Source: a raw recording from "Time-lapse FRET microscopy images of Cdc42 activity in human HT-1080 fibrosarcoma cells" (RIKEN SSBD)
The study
Cells expressing a FRET sensor for Cdc42 (11 recordings) or Rac1 (8 recordings) were replated on collagen-coated glass for about 1 hour, then filmed during spontaneous random migration. The collection was made to relate local GTPase activity to edge protrusion and retraction.

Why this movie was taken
It is one of the Cdc42 recordings, not chosen for any event. A live cell expressing membrane-targeted Raichu-Cdc42 is in 10% serum, with no recorded stimulus or drug. Widefield, 60x oil. Two panels show the same field at the same time. Left, grey: CFP + FRET emission, the amount of sensor, not activity. Right: FRET/CFP ratio, reporting Cdc42 activity, blue (1.62) through green and yellow to red (1.93); brightness follows sensor intensity, and very dim areas are black. Each panel is 111 µm wide, 0.329 µm per pixel. 121 frames; the interval is uncertain (archive 10 min, about 1 min more likely), so use frame numbers. Channels were background-subtracted and smoothed. Bleaching is uncorrected, so slow whole-cell colour drift may be technical; fine speckle is noise, and ratios at dim edges or debris are unreliable.

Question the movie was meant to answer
How does local Cdc42 activity relate, in space and time, to movements of the cell edge?

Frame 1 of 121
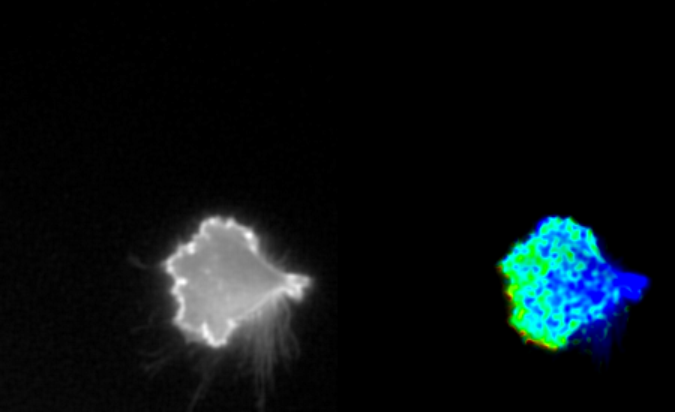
This HT-1080 fibrosarcoma cell crawls by pushing its membrane outward with actin, gripping collagen through integrin adhesions, and pulling in its rear with myosin. Cdc42 is one of the switches thought to steer this: GEFs load it with GTP, GAPs turn it off, and in its active form it can drive Arp2/3 actin branching through N-WASP and engage PAK and the polarity machinery. In Raichu-Cdc42, GTP loading makes the Cdc42 part bind a PAK-derived domain, raising FRET, so the ratio reports the local GEF-GAP balance at the membrane. The recording asks whether that balance rises before, during or after the edge advances, and what it does where the edge withdraws.

The cell is already polarised, with a broad, scalloped margin opposite a narrow tail. Sensor crowds along the margin and in the tail tip, probably because membrane is folded or ruffled there; that is not activity. Thin fibres left on the collagen along the flank beside the tail look like retraction fibres, suggesting that this edge recently withdrew. Cdc42 activity is graded along the same axis, higher toward the broad margin and lowest in the tail, although the extreme values on the dim outermost rim are unreliable. One frame cannot show whether the broad margin is advancing.

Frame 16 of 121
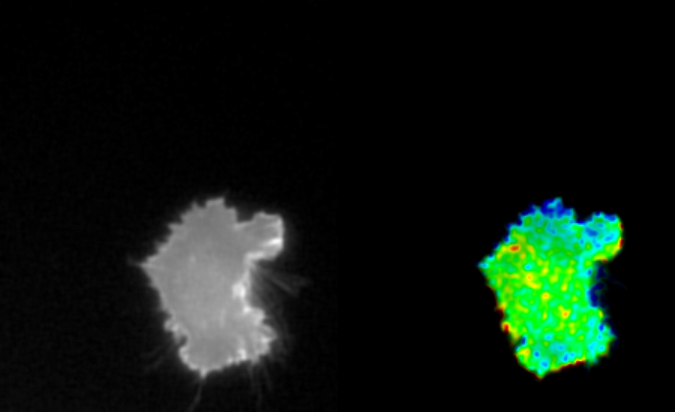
The cell lets go of its tail and re-spreads, then begins to replace its single front with outgrowths at two ends. By frame 2 the tail has collapsed about 14 µm into the body, leaving fibres on the collagen, as expected when myosin tension overcomes rear adhesions. The broad margin then advances about 7 µm until about frame 9, confirming it as a front. Its bright scalloped rim later fades, probably as folded membrane flattens.

From frame 11 a lobe grows from one corner of the old rear and, from frame 10, the opposite end of the cell lengthens, while the rear edge between them stays concave. Part of the original front stalls and pulls in slightly.

The Cdc42 ratio climbs cell-wide over frames 1–5 and then levels off. Other untreated Cdc42 recordings also start low and climb, so this is probably partly a start-of-recording effect. Within the cell, the ratio is highest behind the advancing front through frame 9 and lowest at the rear. Both outgrowths then leave low-ratio regions. The opposite end's margin turns high only as it advances, at frames 11–14, and cools as it stalls by frame 16; the lobe reaches the cell average at frames 12–13 and is low again by frame 16, before any withdrawal. High local Cdc42 activity therefore does not seem necessary to start these protrusions; it appears as they grow.

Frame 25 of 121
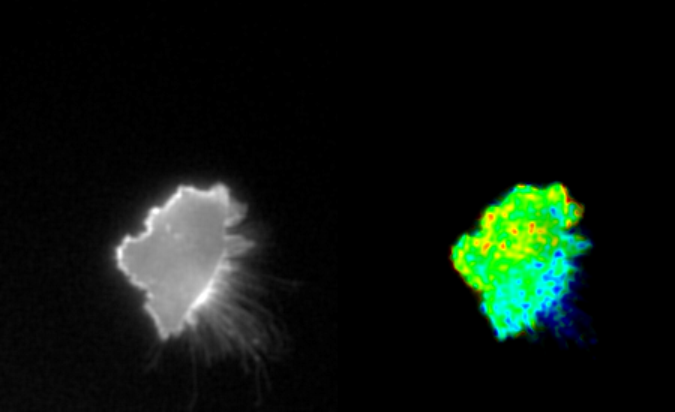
The cell settles the competition between its two outgrowths by dropping both and repolarising toward its old front. A corner of that front advances about 8 µm, mostly by frame 21, and the shoulder beside it follows by about 7 µm, while the lobe at the old rear collapses. The opposite end eases back from about frame 16 and then pulls in quickly from frame 22, leaving a dense fan of retraction fibres and a sensor-rich rim where membrane probably gathers. Myosin contraction against releasing adhesions is the likely cause, though neither is labelled.

Cdc42 activity polarises along this axis. At the advancing corner the ratio rises by frame 17, as the advance begins, and is highest around frames 21–22, as most of it finishes; at the shoulder it turns high only at frame 21, after the edge has begun to move. Activity here may therefore help drive or sustain the front, but does not clearly come first. The lobe's ratio is already low at frame 17 and lowest at frame 19, while it is still extended, so there the loss leads withdrawal. At the opposite end the ratio falls together with the slow easing back and well before the fast phase.

By frame 25 the front's ratio has eased, and small protrusions appear beside the fibres where the lobe was lost.

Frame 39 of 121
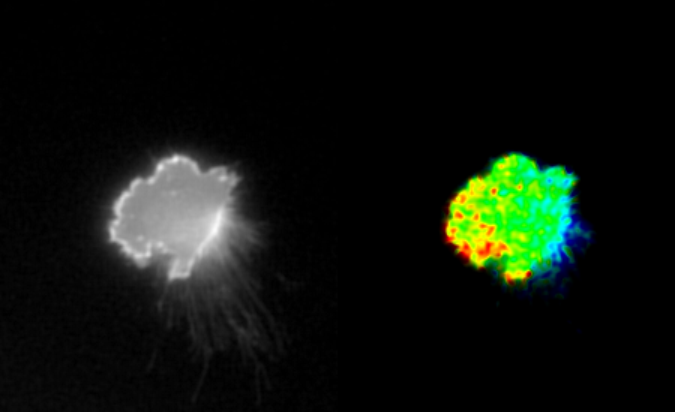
The cell reverses its polarity: one outgrowth fails and a new front forms on the opposite flank, so the repolarisation noted earlier was short-lived. By frame 30 the low-ratio end has withdrawn about 15 µm, half of it in a single step at frame 28, while the small protrusions beside the lost lobe have merged into a pointed outgrowth whose Cdc42 activity rises as it extends. The other flank has pulled in, leaving fibres.

The activity then changes sides. The outgrowth's tip is already low at frame 32, while still extended, and withdraws by frame 37 to a taut edge with fibres. A small high-ratio lobe appears on the opposite flank at frame 32 and broadens into a front about 10 µm farther out by frame 39. Opposite local changes argue against bleaching and fit relocated GEF or GAP activity.

Here the Cdc42 loss precedes retraction, while its rise accompanies early protrusion and persists. The rear margin also turns high around frame 34, before a small protrusion appears there by frame 39, hinting that activation can come first.

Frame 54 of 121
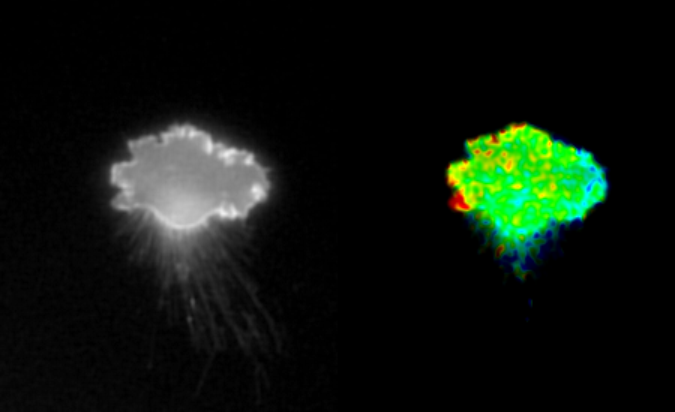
The cell abandons the front it had at frame 39 and builds another at the low-ratio corner beside the taut edge, while the small rear protrusion becomes a tail and is pulled in. The corner first extends a narrow, low-ratio finger by frame 44. The finger swells into a broad lobe as its ratio climbs from frame 45, passing the cell average at frame 47 and peaking around 49–50, so Cdc42 activity here seems to follow initiation and accompany widening, although the finger is thin and dim.

The rear protrusion lengthens from a high-ratio start, drops to a low ratio by frame 49 while still extended, then withdraws about 13 µm between frames 51 and 54, most of it in one step at frame 53, leaving fibres and a smooth, sensor-rich rear. This again places Cdc42 loss before retraction, with myosin tension and adhesion release the probable cause.

By frame 54 the new lobe has slowed and its ratio has fallen, while the old front's flank, after partly withdrawing, re-protrudes with raised Cdc42 activity, its ratio having begun to recover around frame 51, shortly before the edge moves out again.

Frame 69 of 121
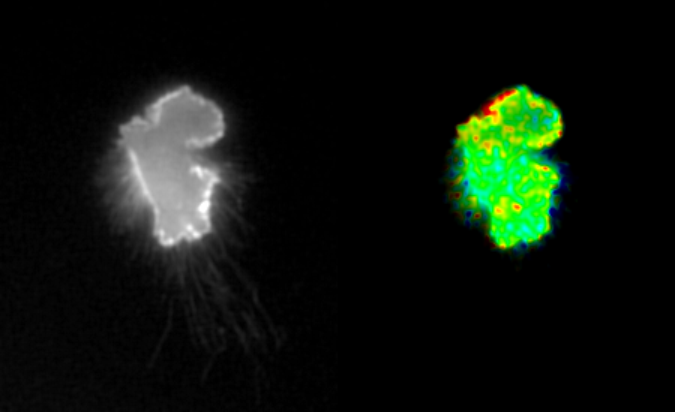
The cell again swaps front and rear, turning its high-Cdc42 flank into a taut rear and regrowing from the side it had just withdrawn. Through about frame 61 that flank advances while the opposite end, already low in Cdc42 at frame 54 and still extended, pulls in. The end loses about 18 µm by frame 61, mostly between frames 56 and 60, leaving short fibres. Cdc42 activity at the flank is high from frame 54, stays high until frame 59 and eases by frame 61. The flank stalls, its ratio is low by frame 67, and by frame 69 most of its withdrawal, about 12 µm, has followed, again fitting loss before retraction and probable myosin pulling.

Two outgrowths then flank the withdrawn edge. One begins as a low-ratio nub at frames 59–61 and becomes more active as it extends by frame 64, like the earlier finger. The other starts to protrude at about frame 62, with activity already raised behind it by frame 61. The nub's interior eases at frame 65 while it is still spreading; the other outgrowth eases by frame 67 as its advance stalls. Cdc42 activity may therefore mark early growth, but high activity is not required to maintain it.

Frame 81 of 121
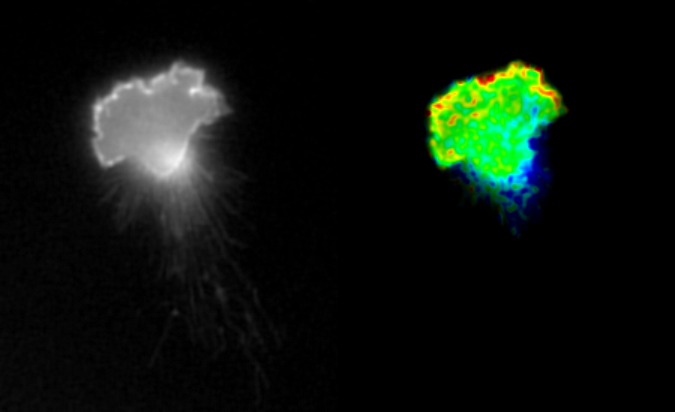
The cell settles on one front again, pulling its whole long axis into a broad fan that advances away from the old fibres. The new front starts where the taut flank meets the upper end. Cdc42 activity there is already modestly raised at frame 69, before a small bump appears at frame 71, then climbs as the bump becomes a lobe about 9 µm farther out. Activity rising this early fits a role in starting this protrusion, unlike the low-ratio finger and nub.

The neighbouring lobe at the same end drops to a low ratio by frame 73 while still extended, then withdraws by frame 77: another loss before retraction. The low-ratio lower body narrows into a tail by frame 79 and snaps in about 20 µm by frame 81, probably by adhesion release under myosin tension, leaving fibres and a sensor-bright, probably thickened rear.

By frame 81 activity has eased inside the lobe but lines the whole front, including a corner re-protruding where the failed lobe was lost.

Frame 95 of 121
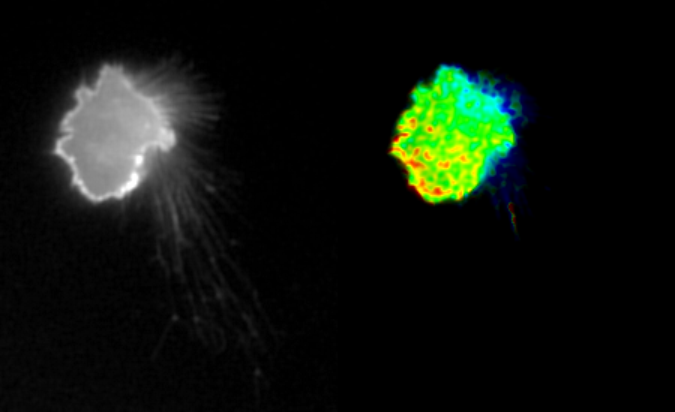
The cell breaks its fan-shaped front into two competing ends, then keeps only one, turning its direction of advance by roughly a right angle. The re-protruding corner first fills out into a rounded lobe with a high-Cdc42 rim at frame 83. Its activity eases by frame 86 and is low by frame 88, yet the lobe stays nearly fully extended through frame 89 and has given way only slightly by frame 90. It then pulls back, about 13 µm from its full extent by frame 93 and 18 µm by frame 95, leaving a taut edge and a fresh fan of fibres, so loss again leads retraction by several frames.

At the opposite corner, beside the old rear, Cdc42 activity concentrates by frame 86, before most of a roughly 10 µm advance that ends around frame 93. Like the bump at frame 71, this fits activity helping to launch or drive protrusion. The two ends may be competing for shared GEFs or membrane tension, which the sensor cannot distinguish.

By frame 95 the new lobe has nearly stalled and its activity has eased slightly, while a sensor-rich margin, probably ruffled, faces the fibres.

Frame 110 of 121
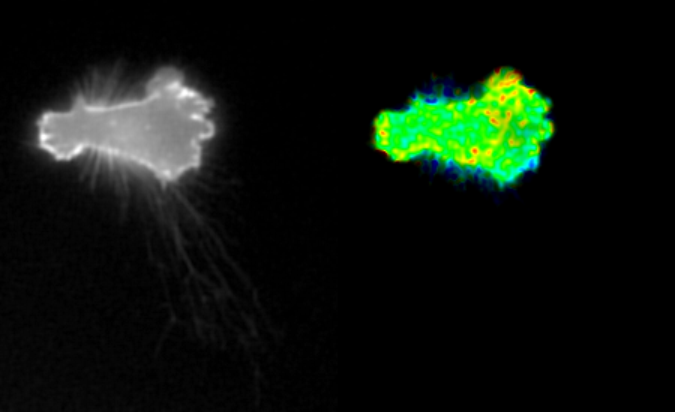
The cell loses the front it had kept at frame 95 and stretches into two opposing fronts along a new axis. The old lobe's Cdc42 activity eases by frame 97 and its rim is low by frame 100. Most of its roughly 13 µm withdrawal then follows by frame 103, leaving a taut, fibre-lined edge: again loss before retraction.

Meanwhile, a nub facing the old fibres becomes a high-activity lobe by frame 100, then broadens as its activity eases. A rival lobe bulges from the low upper tip from frame 98, still at no more than average activity; only its edge is high at frame 99 and the whole lobe by frame 100, so here activation follows the start of protrusion. It eases by frame 105 while extended, and its whole flank has collapsed by frame 110, a loss of about 16 µm. A bud beside it, active as soon as it emerges around frames 103–105, becomes the second front, with activity easing as it lengthens.

The concave, fibre-lined waist suggests that both fronts pull against each other under myosin tension. A newly active lobe at the broader end's upper corner may tip that balance, although that end's lower corner stays extended at low activity.

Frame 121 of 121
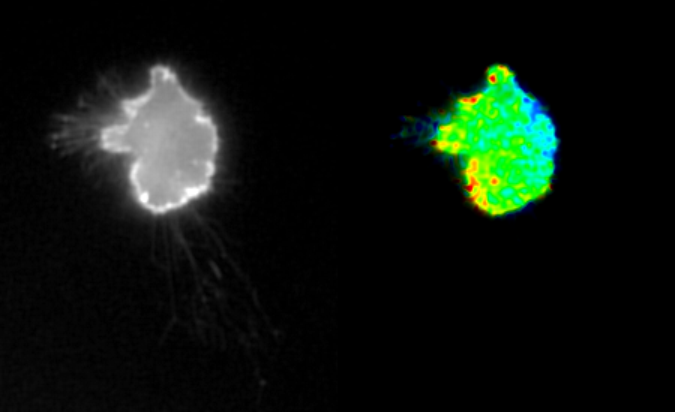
The cell resolves its two opposing fronts by dropping the narrower one, then swings polarity back toward the withdrawn side. The narrow end's Cdc42 activity is low by frame 112, with the end still nearly fully extended. It then withdraws about 22 µm, almost all by frame 116, leaving dense fibres, again loss before retraction though by only a frame or two, with myosin tension the probable cause.

The broader end wins, but not through the upper lobe I suggested: that lobe's activity fades by frame 113. Instead, its far margin pushes out about 6 µm between frames 113 and 117, and the low-activity lower corner, which has just begun to bulge, turns high by frame 114 and grows about 10 µm into a broad lobe, so low activity does not commit an edge to retract. By frame 121, small active protrusions also push back among the new fibres.

The far margin is now low and mostly still extended, though its upper part has pulled in. The movie ends before showing whether the rest follows. Overall, Cdc42 loss begins before retraction more consistently than its rise precedes protrusion: on average the ratio starts falling two or three frames before fast withdrawal, but peaks about three frames after an edge starts to advance.

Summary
This HT-1080 cell migrates by repeatedly building and abandoning fronts. Actin probably pushes each edge out, adhesions hold it, and myosin tension pulls losing edges in; none of these is labelled. Raichu-Cdc42 reports the local GEF-GAP balance at the membrane.

The cell starts with a front and tail, collapses the tail by frame 2 and re-spreads. It repolarises toward the old front by frame 25, then reverses by frame 39. Fronts keep changing sides through frame 69, usually with one end active and growing while another falls low and withdraws. The cell gathers into a single fan by frame 81 and turns by frame 95. It splits into two opposing fronts by frame 110, then drops the narrower one by frame 117. At frame 121 active protrusions point back toward the withdrawn side. The cell ends roughly 50 µm from its start after many turns, so its polarity is short-lived, as expected for unguided migration.

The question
Partly answered. Cdc42 activity is higher at growing edges than at withdrawing ones, and along the whole edge it matches movement best about one frame after that movement (correlation about 0.66). Where an edge starts to advance, activity is on average slightly below the cell mean beforehand and peaks about three frames later, as at the finger of frame 44, the nub of frames 59–61 and the lobe of frames 98–100. It rises with or before growth in some cases (frames 34–39, 69–71, 86–93). Before fast withdrawal activity begins to fall two or three frames ahead (32–37, 49–54, 73–77, 88–93, 112–116) but is lowest only afterwards. A low corner can reactivate (frame 114), so low activity does not dictate retraction. In three other untreated recordings activity also peaks two or three frames after protrusion begins; across the whole edge it trails movement by a frame in one and is synchronous in two, where most of the loss comes during retraction, so the early loss may not be general. In PDGF-stimulated rat fibroblasts with a different sensor, Cdc42 even stays active during retraction (PMC4766498). Dim rims and frame timing remain uncertain, and the correlations do not show cause.

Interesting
1. Cdc42 activity usually peaks after an edge is already advancing, so it may reinforce or stabilise protrusions that something else, such as Rac1, starts. I am fairly confident of the delay in this cell, unsure of the mechanism. Image Rac1 and Cdc42 sensors in the same cell at short intervals, and inhibit or activate Cdc42 locally by light at a new protrusion.

2. Edges stay extended after Cdc42 activity begins to fall, then withdraw quickly (frames 49–54, 88–93). Adhesions may hold until tension exceeds a threshold. I am fairly confident of the delay here and unsure of the mechanism. Inactivate Cdc42 locally while imaging myosin and adhesions, and test whether myosin inhibition lengthens the delay.

3. Long fibres persist far behind the cell, with small sensor-bright swellings (frames 95, 121). These could be migrasomes, which form on the tips or crossings of retraction fibres (PMC5674152), or simple fibre crossings or debris; identity is very uncertain. Tetraspanin-4 labelling and electron microscopy would distinguish them. Protrusions sometimes restart beside fresh fibres (frames 25, 81, 121), but no more often than expected from how much of the resting edge faces recently covered ground, so this movie gives no sign that fibres guide them.

